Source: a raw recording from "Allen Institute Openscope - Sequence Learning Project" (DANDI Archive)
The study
Head-fixed mice on a running wheel passively watch three 2 s natural movie clips (A, B, C) while two-photon microscopy images four visual cortical areas at two depths each. It asks whether cortical neurons come to predict a trained sequence, A-B-C, and whether this is common to several areas.

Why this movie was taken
It is one of many routine recordings, not chosen for its content, and may be uneventful. Mouse 686385 (female, 167 days, Cux2-CreERT2;Camk2a-tTA;Ai93) is awake, 58 min into a training session, in the random-order block after 500 A-B-C repeats; three earlier training sessions. Area AM, 175 µm deep, single plane. GCaMP6f in upper-layer excitatory neurons brightens when a cell fires. Left: fluorescence, fixed contrast. Right: dF/F against each pixel's clip median, 0% black to +65% white; flickering speckle is noise. 142 frames over 59.26 s, about 0.42 s apart, each averaging 4 raw frames; smoothed; 1.21 µm pixels; motion-corrected by the authors. Stimuli (A, B, C or grey screen) change every 2 s from 0.8 s: C, grey, grey, A, grey, B, C, grey, C, A, B, B, grey, A, C, B, C, grey, grey, grey, A, B, B, grey, C, A, C, B, C, A. Mean running speed is 0 until 30 s, 12 cm/s at 30-33 s, then 29-50.

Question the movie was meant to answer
Which cells or regions change in fluorescence, when, and does any change relate to the stimuli or running?

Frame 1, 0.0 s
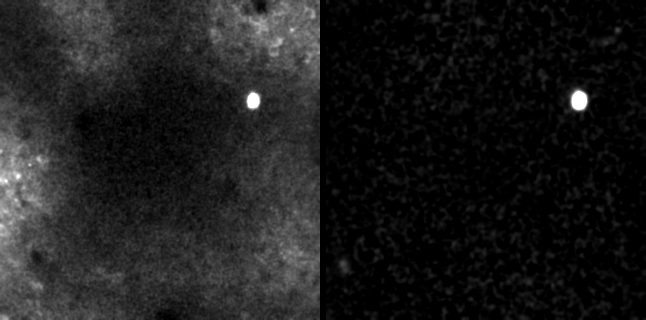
We are looking at upper layer 2/3 of area AM, a higher visual area, where Cux2-lineage excitatory neurons carry GCaMP6f. When such a neuron spikes, calcium enters through voltage-gated channels and the sensor brightens within tens to hundreds of milliseconds, then fades over roughly a second or less after a brief burst, so sustained brightness implies repeated firing. These cells combine visual drive, recurrent and feedback input, and state signals that in other mouse visual cortex recordings vary with locomotion. Here, clips A, B, C and grey come in random order after long A-B-C training, and the mouse will start running halfway through, so both stimulus and behavioural state can be compared.

At the start the mouse is still, and the first listed clip, C, is 0.8 s away. One neuron already holds high calcium: its compact soma exceeds the dF/F ceiling, so it is well above its own median and not merely a heavily labelled cell. It must have fired before or as the clip began, so C cannot be the cause. Apart from a weak spot on the opposite side of the field, the other cells and neuropil sit near baseline. The dim central tissue probably lies under a vessel or expresses little sensor, so silence there is weak evidence of inactivity.

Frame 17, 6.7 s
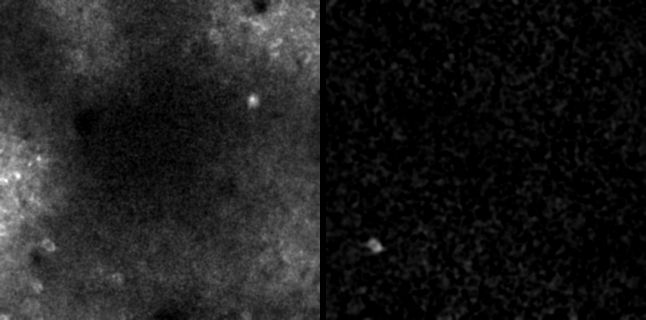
The first neuron stops firing strongly and clears its calcium. The decline is already under way between 0.0 and 0.4 s, before C begins, judging from the dimmer rim of the soma, which the display does not clip. It then runs smoothly through C into grey: the soma is above the dF/F ceiling to 2.5 s, partial at 3.4 s, faint at 4.6 s and back at its median by about 6.3 s. C therefore neither started nor visibly interrupted it. Pumps and exchangers probably extrude the calcium as GCaMP6f releases it, though a few late spikes could stretch the fall. It remains brighter than its neighbours at rest, so it is probably also rich in sensor, which would itself buffer calcium and slow the clearance.

Other neurons then fire mostly one at a time: one beside the upper vessel that begins at 2.9 s, about 0.1 s after C ends, peaks at 3.4 s and is down by 4.2 s, weak ones at 3.8 and 5.5 s, and now a ring-shaped soma across the field, just before A. With the mouse still, this looks like sparse, unsynchronised firing. Late images in C are as good a candidate for the vessel-side cell as C's ending, and one trial cannot show either.

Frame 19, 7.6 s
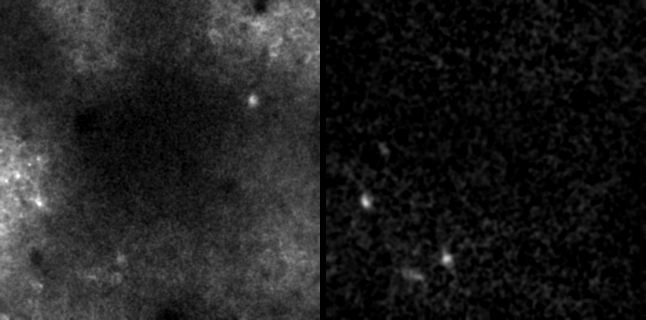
Several neurons now fire close together, the first near-coincident activity so far, and it falls within clip A, which began at 6.8 s. Two compact somata, quiet at 7.1 s, load with calcium by 7.6 s, one beside the densely labelled tissue and one nearer the centre. An elongated patch next to the second, barely above noise at 7.1 s, also brightens; it could be adjoining somata or dendrites. A fourth spot is weak.

The two somata rise roughly 0.3-0.8 s after A starts, later than the usual 50-100 ms onset latency in mouse visual cortex, so a later image in the clip is a better candidate than its onset. Shared spontaneous drive is equally possible on one trial; running is not, as the mouse is still. The later A trials can test this.

The ring-shaped soma, active before A, fades at 7.1 s and reaches baseline by 7.6 s, as expected after a brief burst. The first neuron stays at its median, so A has not recruited it so far.

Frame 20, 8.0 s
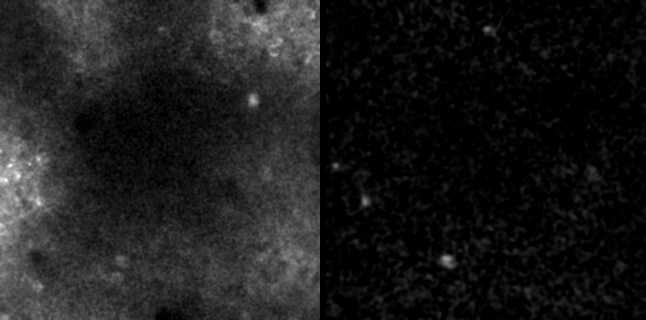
The cells that fired together early in clip A now separate in time, so this is a brief, staggered burst and not a sustained population response to A. The soma beside the densely labelled tissue has dimmed clearly 1.2 s into the clip, so its firing has probably stopped or slowed. The more central soma keeps a high signal over a broader area, with only a slightly lower peak; it probably fired later or longer, though a small focal shift could also widen it. The elongated patch and the weak fourth spot have returned to noise within one frame, as a few spikes would allow with GCaMP6f's fast decay.

Two other sites brighten weakly: one near the upper edge of the field, and a small one within the densely labelled tissue that could be a dendrite or part of a soma. Different cells may follow different images in A, but spontaneous firing would look the same on one trial. The mouse is still stationary.

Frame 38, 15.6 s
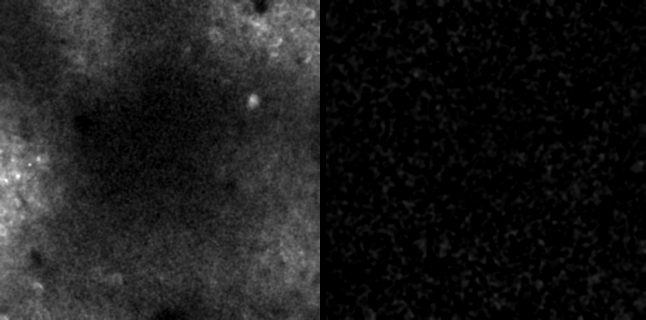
Firing passes between different neurons through grey and B, so activity stays sparse and follows no simple clip-on, grey-off rule. In grey the strongest cell is a soma above the centre: it is at baseline at 8.8 s, near the dF/F ceiling at 9.2 s with a faint process, probably a dendrite, and peaks at 9.7 s, 0.4-0.9 s into the grey that replaced the trained B after A. An offset or omission signal is possible, but so are late drive from A and spontaneous firing. By 10.5 s it is nearly at baseline. Others follow late in grey, including the soma beside the upper vessel.

Within B two somata fire in order. One near the upper edge is lit at 11.8-12.2 s, 1.0-1.4 s into the clip, then another above the centre, nearly 90 µm from the grey-active cell, reaches the ceiling at 12.6 s, 1.8 s in. It is fading by 13.0 s, so C cannot have started it; a late-B image or chance could.

C is nearly silent until 14.7 s, when one soma and a few weak spots light. At 15.1 s, in grey, branched processes at the upper edge, probably dendrites, glow with no lit soma beside them. Now no cell stands above noise. The first neuron shows no response during this C, further weakening C as its driver. The mouse remains still, so running explains none of this turnover.

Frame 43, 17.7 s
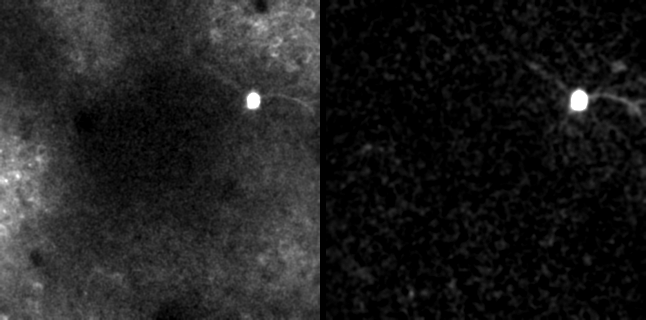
The first neuron fires again, more strongly than any other cell in this interval. Its soma is at its median at 16.8 s, rises by 17.2 s, about 0.4 s into C, and exceeds the dF/F ceiling at 17.7 s, so it is probably firing repeatedly. Calcium now also fills thin processes leaving opposite sides of the soma, one long and curved. These are probably dendrites, where back-propagating spikes would open voltage-gated calcium channels.

This timing fits drive by images early in C and reopens C as a candidate, but the neuron stayed quiet during the previous C and was already active before the first. A spontaneous burst, or a response dependent on internal state, remains plausible.

A neighbouring patch, probably a partly out-of-focus cell, starts first, at 16.4 s in grey, and fades from 17.2 s. That order alone does not show that it drives the first neuron. A ring-shaped soma farther away also brightens briefly at 16.8 s. The mouse is still stationary.

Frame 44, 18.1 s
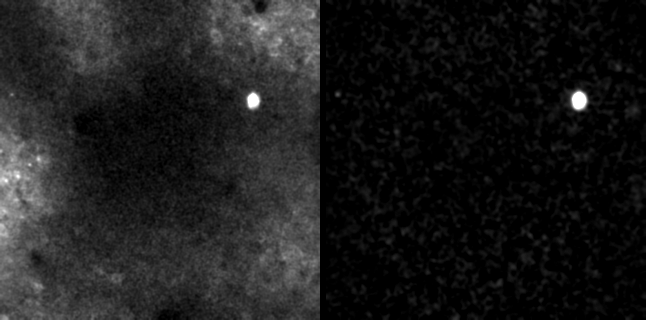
The first neuron has probably stopped its strongest firing, and calcium is leaving its thin processes before its soma. Both processes lit at 17.7 s sink into noise by 18.1 s, a fall of more than three-quarters, while the dimmer rim of the soma, which the display does not clip, keeps about half of its signal. An equal fractional fall would have left the processes visible. A thin dendrite has much more membrane per unit volume than a soma, so pumps and exchangers should clear it faster. A slight focal shift could add to their loss, although the soma remains in view.

Clip C is still playing, 1.3 s after its onset, so this looks like a short burst early in C and not firing sustained through the clip. That does not separate a response to early images from spontaneous firing. No other neuron clearly joins it, so the burst recruits no visible local population.

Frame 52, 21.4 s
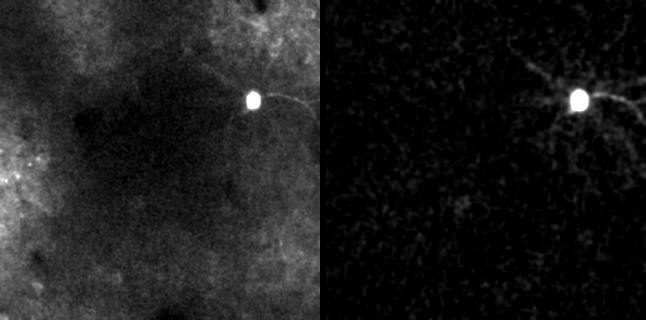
The first neuron fires a second, larger burst before fully clearing the last one. Its soma decays smoothly from C into A, dropping below the dF/F ceiling by 19.3 s and reaching a faint residue at 20.6 s, which supports the view that strong firing had ended by 18.1 s. The soma is climbing again by 21.0 s, only 0.2 s after A gave way to B. At 21.4 s it exceeds the ceiling, its unclipped rim is about a quarter brighter than at 17.7 s, and calcium fills several branching processes, more than before. These are probably dendrites invaded by back-propagating spikes.

The restart falls somewhere between late A and early B, so it could reflect either clip. A strong burst outside C argues against selectivity for C alone; intermittent, internally driven bursting fits as well, still without running.

Elsewhere firing stays sparse. The compact, more central soma of the first A's pair fires again 1.0 s into this A and fades by 20.2 s, close to its earlier phase of 0.8 s, so an image near the middle of A may drive it. Its partner beside the densely labelled tissue stays silent, so A does not reliably recruit the pair together.

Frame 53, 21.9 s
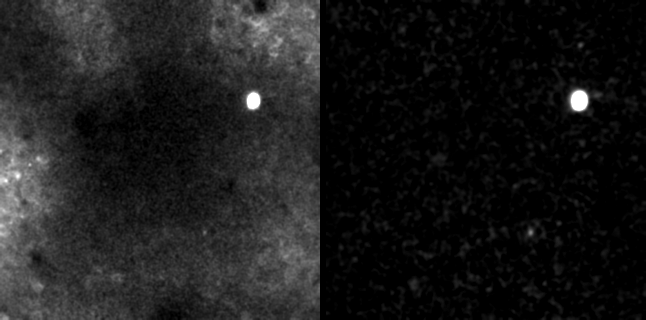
The first neuron has probably ended the strongest part of its second burst, about 1.1 s into B, and its dendrites again lose calcium signal before its soma. The branching processes that stood clearly above noise at 21.4 s lose about three-quarters of their signal within one frame, leaving only a faint stub beside the cell body. The rim of the soma, which the display does not clip, drops by only about a fifth.

This repeats the 17.7-18.1 s sequence, which favours fast clearance from thin, high-surface dendrites over a chance focal shift. A few continuing spikes cannot be excluded. Strong firing therefore seems to come in short bursts and not to last through B, but a brief response to one image remains possible. The next clip, also B, offers a test.

A small spot elsewhere, perhaps a dendrite or the edge of another soma, brightens weakly at the same place that lit 1.4 s into the first B; no visible local population joins in.

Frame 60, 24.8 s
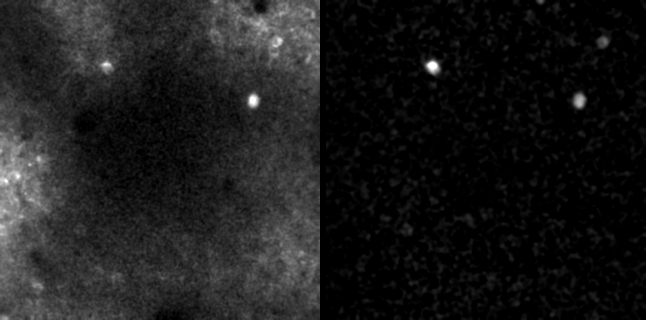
A neuron above the centre fires late in two consecutive B clips, as it did in the first B, the best evidence so far for a clip-locked response. Its soma begins to brighten at 22.3 s and is strong at 22.7 s, about 1.9 s into the clip. It falls to a fraction of that by 23.5 s, then climbs again from 24.4 to 24.8 s, 1.6-2.0 s into the next B. At 12.6 s the same soma peaked 1.8 s into B, so it has now fired late in all three B clips and at no other time. An image late in B probably drives it; because its rises began before B ended, the end of the clip cannot be the cause. Spontaneous coincidence is now unlikely, though three trials remain few.

The first neuron does not burst again in the second of these Bs. Its soma declines smoothly, dropping below the dF/F ceiling by 24.8 s, which weakens B as a reliable driver and leaves late A or internal bursting. The weak spot seen at 21.9 s peaks at 22.3 s and fades after 22.7 s, and a ring-shaped soma beside the upper vessel brightens about 0.7 s into the second B, then dims. The mouse is still stationary.

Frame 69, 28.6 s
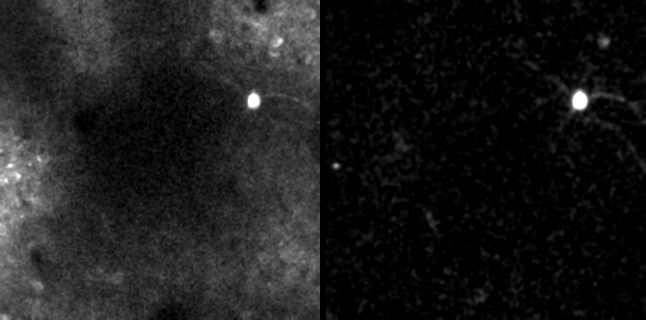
The first neuron fires its third strong burst since 17 s, late in A and before running begins. Its slow decline through grey is interrupted by a modest brightening at 26.5-26.9 s that begins before A at 26.8 s, so A did not start it; perhaps it is only a few spikes. It is near its median by 27.7 s. By 28.6 s, 1.8 s into A, its soma exceeds the dF/F ceiling and calcium fills several branching, probable dendrites, including a long curved one, as in the earlier bursts.

B cannot explain this burst, so late A gains some support as the source of the 21.0 s one. The match is loose: that rise was still under way 2.2 s after A's onset, and the cell stayed quiet through the first A. With an early-C burst as well, intermittent internal bursting remains plausible.

The neuron above the centre is faint by 25.2 s and silent by 26.1 s, so its late-B firing was brief. A soma near the lower edge fires strongly at 25.6 s, in grey. The lower, more central soma that fired in both earlier A clips fires again at 27.7 s, 0.9 s into A, its third match, so a mid-A image probably drives it. Other single cells brighten at 28.2 s without clearly joining the burst.

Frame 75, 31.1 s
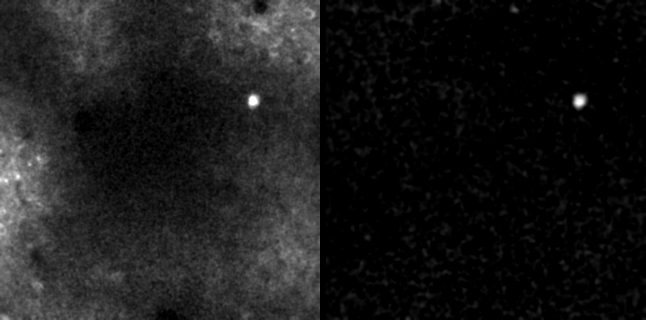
The first neuron's burst builds through the switch from A to C, then ends abruptly. At 29.0 s its soma covers more area above the dF/F ceiling and calcium reaches farther along two dendrites on opposite sides, so firing probably continued to about the start of C. Because the burst was already strong during A, C cannot have started it, though early C might have added spikes. By 29.4 s the dendrites are back in noise, the third time they have cleared before the soma, whose unclipped rim has lost only about a fifth. The soma then declines smoothly, close to the ceiling only at its centre by 31.1 s. This is slower than in most other cells here, which lose well over half their signal within one frame after a burst, as expected if this one holds a larger calcium load or more sensor.

The mouse starts to run at some point between 30 and 33 s, so it may or may not be moving yet; nothing interrupts this decline. The weak spots seen at 28.6 s are gone by 29.0 s, and a faint patch near the neuron is gone by 29.8 s. The rest of C and the start of B are nearly silent elsewhere, so any effect of running onset is still to come.

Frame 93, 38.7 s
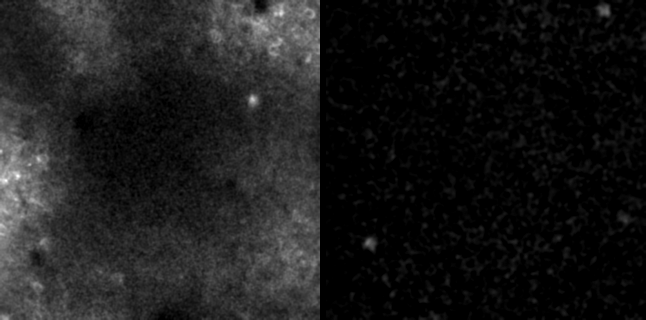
Several neurons fire in turn through B, then fall quiet, so the start of running comes with a brief, staggered burst and no sustained activation. A soma near the upper edge that no earlier B recruited is strong from 31.5 s and exceeds the dF/F ceiling at 31.9 s. Beside it the upper-edge soma of the first B lights 1.1-1.6 s into the clip with a branching process, probably a dendrite. The late-B neuron follows, above the ceiling at 32.4-32.8 s, its fourth B in four. The mouse begins running between 30 and 33 s, so arousal may have recruited the newcomers, but the late-B response needs no such help. By 33.6 s only a faint residue remains.

The first neuron clears to a residue by 32.4 s and stays at its median through C and grey, so running does not drive it. Fluorescence across the field sags by about 3% to a low at 34.0 s and recovers by about 37 s. Quieter neuropil, blood-vessel dilation or a small focal change could do this, and comparable swings occur at rest in this mouse.

A soma beside the upper vessel starts by 34.9 s, too near C's end to assign, peaks at 35.3 s, nearly fades, then fires again at 36.1 s in grey and still glows faintly now. A lower soma now joins weakly, still in grey.

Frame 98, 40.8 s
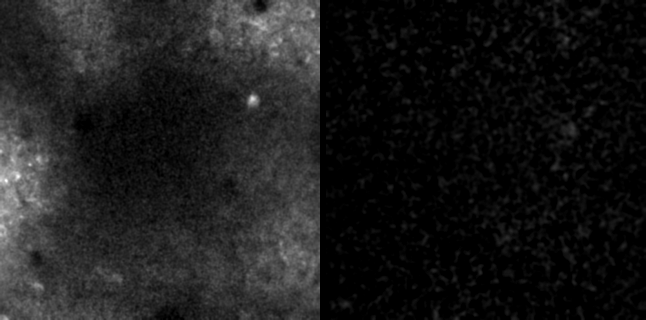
A soft-edged source beside the first neuron becomes briefly active during the third consecutive grey, so firing here needs no clip. A faint rise appears at 39.5 s, the source peaks at 39.9 s about 1.1 s into this grey, and it fades to a trace by now. It lies at the site, about 36 µm from the first neuron, that lit at 16.4-16.8 s just before that neuron's burst. This time the first neuron does not follow, so the source does not reliably drive it. Its blurred edge suggests a soma just out of focus or a tangle of active dendrites and axons, not a sharply focused cell body. Spontaneous or running-related input probably drove it, although a small depth shift during fast running could also produce part of this weak, diffuse signal.

The lower soma that joined at 38.7 s is still lit at 39.1 s, with a short process, perhaps a dendrite, and is at baseline by 39.5 s. The soma beside the upper vessel fades to near noise by 39.1 s. The first neuron stays at its median throughout, so fast running in grey does not trigger its bursts. A is only now beginning, so this frame cannot test it.

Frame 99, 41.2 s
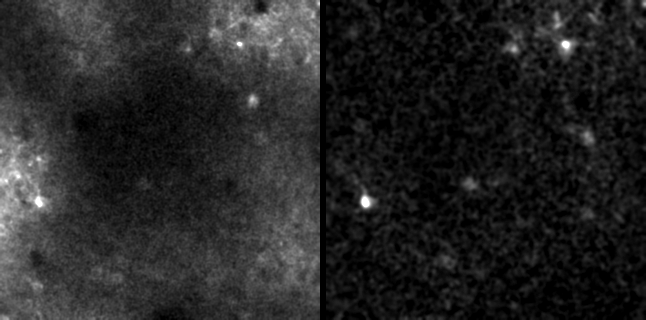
Several neurons fire together about 0.4 s into A, the most synchronous response of the movie so far and the first A shown while the mouse runs. All were quiet at 40.8 s. One compact soma at the edge of the densely labelled tissue and another near the upper vessel now reach the dF/F ceiling, while weaker sources light near the upper edge, the centre and the first neuron. The last of these lies apart from the fading soft-edged source.

This fits drive by A's onset or early images after 6 s of grey, which could have relieved adaptation. The soma by the dense tissue is the one active in the first A, but it was silent in the two A clips between, so A recruits it only sometimes. Running need not help: during visual stimuli, activity in AM more often falls than rises with running speed [PMC8967903]. Fluorescence across the whole field lifts by about 5%, the largest such rise so far. Outside the active cells the fixed outlines match the rest of the movie, so shared neuropil input is more likely than a depth shift. The first neuron stays at its median, so early A does not drive it.

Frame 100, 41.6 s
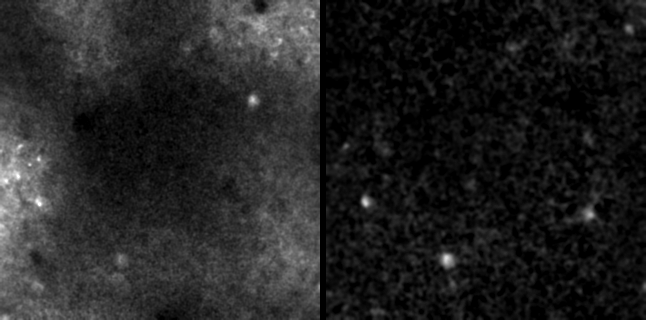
The population moves quickly from one set of neurons to another within clip A, so this is a brief, staggered response and not firing sustained through the clip. By 0.8 s into A, the soma at the edge of the densely labelled tissue has dropped below the dF/F ceiling but is still lit. The sources near the first neuron and the centre have sunk towards noise, and the soma near the upper vessel has fallen from the ceiling almost to noise, as expected after only a few spikes. Meanwhile the lower soma that was barely visible at 41.2 s becomes the strongest in the field, and weaker cells brighten below the first neuron and near the upper edge.

The lower soma is the one that fired 0.8-1.2 s into every earlier A, now its fourth in four and the first while the mouse runs, so it probably follows a mid-A image in both states. The other cells are less regular: successive images may drive them in turn, but staggered spontaneous activity is not excluded. The field-wide lift persists, only slightly smaller. The first neuron stays at its median.

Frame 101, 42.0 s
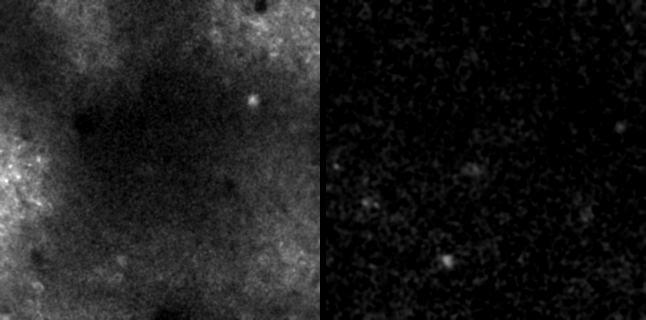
Clip A's brief population burst is dying away well before the clip ends, as the early-active neurons clear calcium and few others replace them. By 1.2 s into A, the A-locked lower soma is the strongest left but has dimmed, and the soma at the edge of the densely labelled tissue has nearly reached noise. The cell below the first neuron keeps only a trace, and the one near the upper edge is gone. Such fast falls suit GCaMP6f after a few spikes.

Only two weak sources appear: a broad, soma-sized patch near the centre, beside the spot lit two frames earlier, and a small one near the first neuron. They could follow a later image, but both are barely above noise. Fluorescence across the field returns to about its level before A, so the shared, probably neuropil, input was as brief as the cells' own firing. The first neuron remains at its median, unlike late in the previous A; that later window is still to come.

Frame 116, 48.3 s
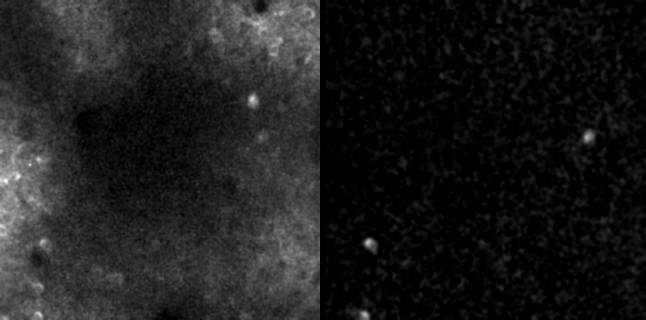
Two neurons repeat their activity in order in consecutive B clips, at the phases seen at rest, which makes B-locked responses during running much more convincing. The upper-edge soma is lit at 44.1 and 46.2 s, 1.3-1.4 s into each B. The late-B neuron below it exceeds the dF/F ceiling at 44.6 s, 1.8 s into the first, and again at 46.2-46.7 s, 1.4-1.9 s into the second. It starts somewhat earlier the second time, about 1.0 s in, and stays lit at 47.1 s. It has now fired late in all six B clips shown, three before running and three around or after its start, so a late-B image probably drives it whatever the mouse is doing. The A-locked lower soma also brightens weakly at 46.7 s, as it did late in the previous B, so it is not exclusive to A. A pair at the lower edge is clear in the first B but weak in the second.

By 48.3 s, 1.5 s into grey, the B-active somata are quiet, and others fire below the first neuron, near the densely labelled tissue and at the lower edge, probably spontaneously or from running-related input. The first neuron is at its median late in A and throughout, so late A does not drive it reliably.

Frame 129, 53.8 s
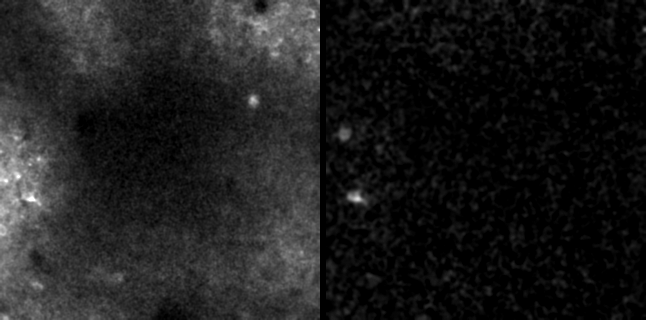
Firing stays sparse during fast running and passes between small sets of neurons through grey, C and A. At 48.8 s, still in grey, a lower-edge soma reaches the dF/F ceiling and the soma beside the upper vessel fires. At 49.2 s, 0.4 s into C, both are fading while a few weak sources near the upper edge and a faint field-wide lift appear. The rest of C is almost silent.

In A, the lower soma is faint at 0.5 s, peaks at 0.9 s and leaves only a trace by 53.0 s. This is the cell that fired at the same phase of every earlier A, now five in five, so a mid-A image probably drives it at rest and during running. The near-synchronous early response at 41.2 s is absent, so A's onset and running do not reliably cause it; relief from adaptation after long grey is possible.

Now, 1.0 s into C, an elongated source in the densely labelled tissue and a rounder, soma-like one above it fire together. The elongated source was barely above noise at the same site 1.2 s into the previous C and did not respond in the earlier ones, so C-locking is only a hint. The first neuron stays at its median, further weakening early C as its driver.

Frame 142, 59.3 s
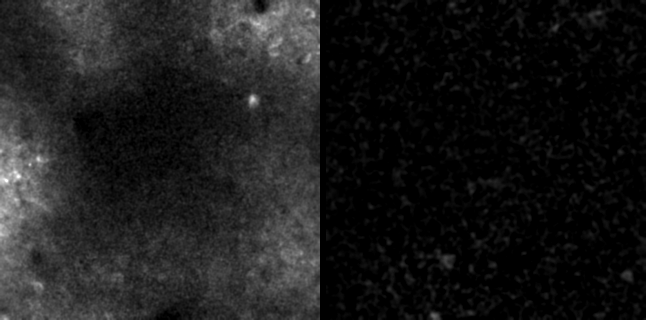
The late-B neuron above the centre fires again, completing the best stimulus-related pattern in this movie. It stands out at 56.3 s, 1.5 s into B, and exceeds the dF/F ceiling at 56.7 s, 1.9 s in, beside a spot near the upper edge; both are near noise by 57.2 s. It has now fired late in all seven B clips, at rest and during running, and at no other time, so a late-B image very probably drives it. The upper-edge soma that usually precedes it brightens only weakly this time. A broader, weak source at 54.6 s, late in C, lies beside the late-B neuron and is probably another cell.

The elongated source in the densely labelled tissue has cleared by 54.6 s. It flickers weakly at 55.1 s, in B, and again 0.8 s into the next C, so its C-locking remains only a hint.

Now, 0.5 s into A, a few weak spots appear in the lower field. One is the A-locked lower soma, as faint as at this phase of the previous A, but the clip ends before its usual peak. The first neuron stays at its median, and continued fast running produces no sustained or widespread activation.

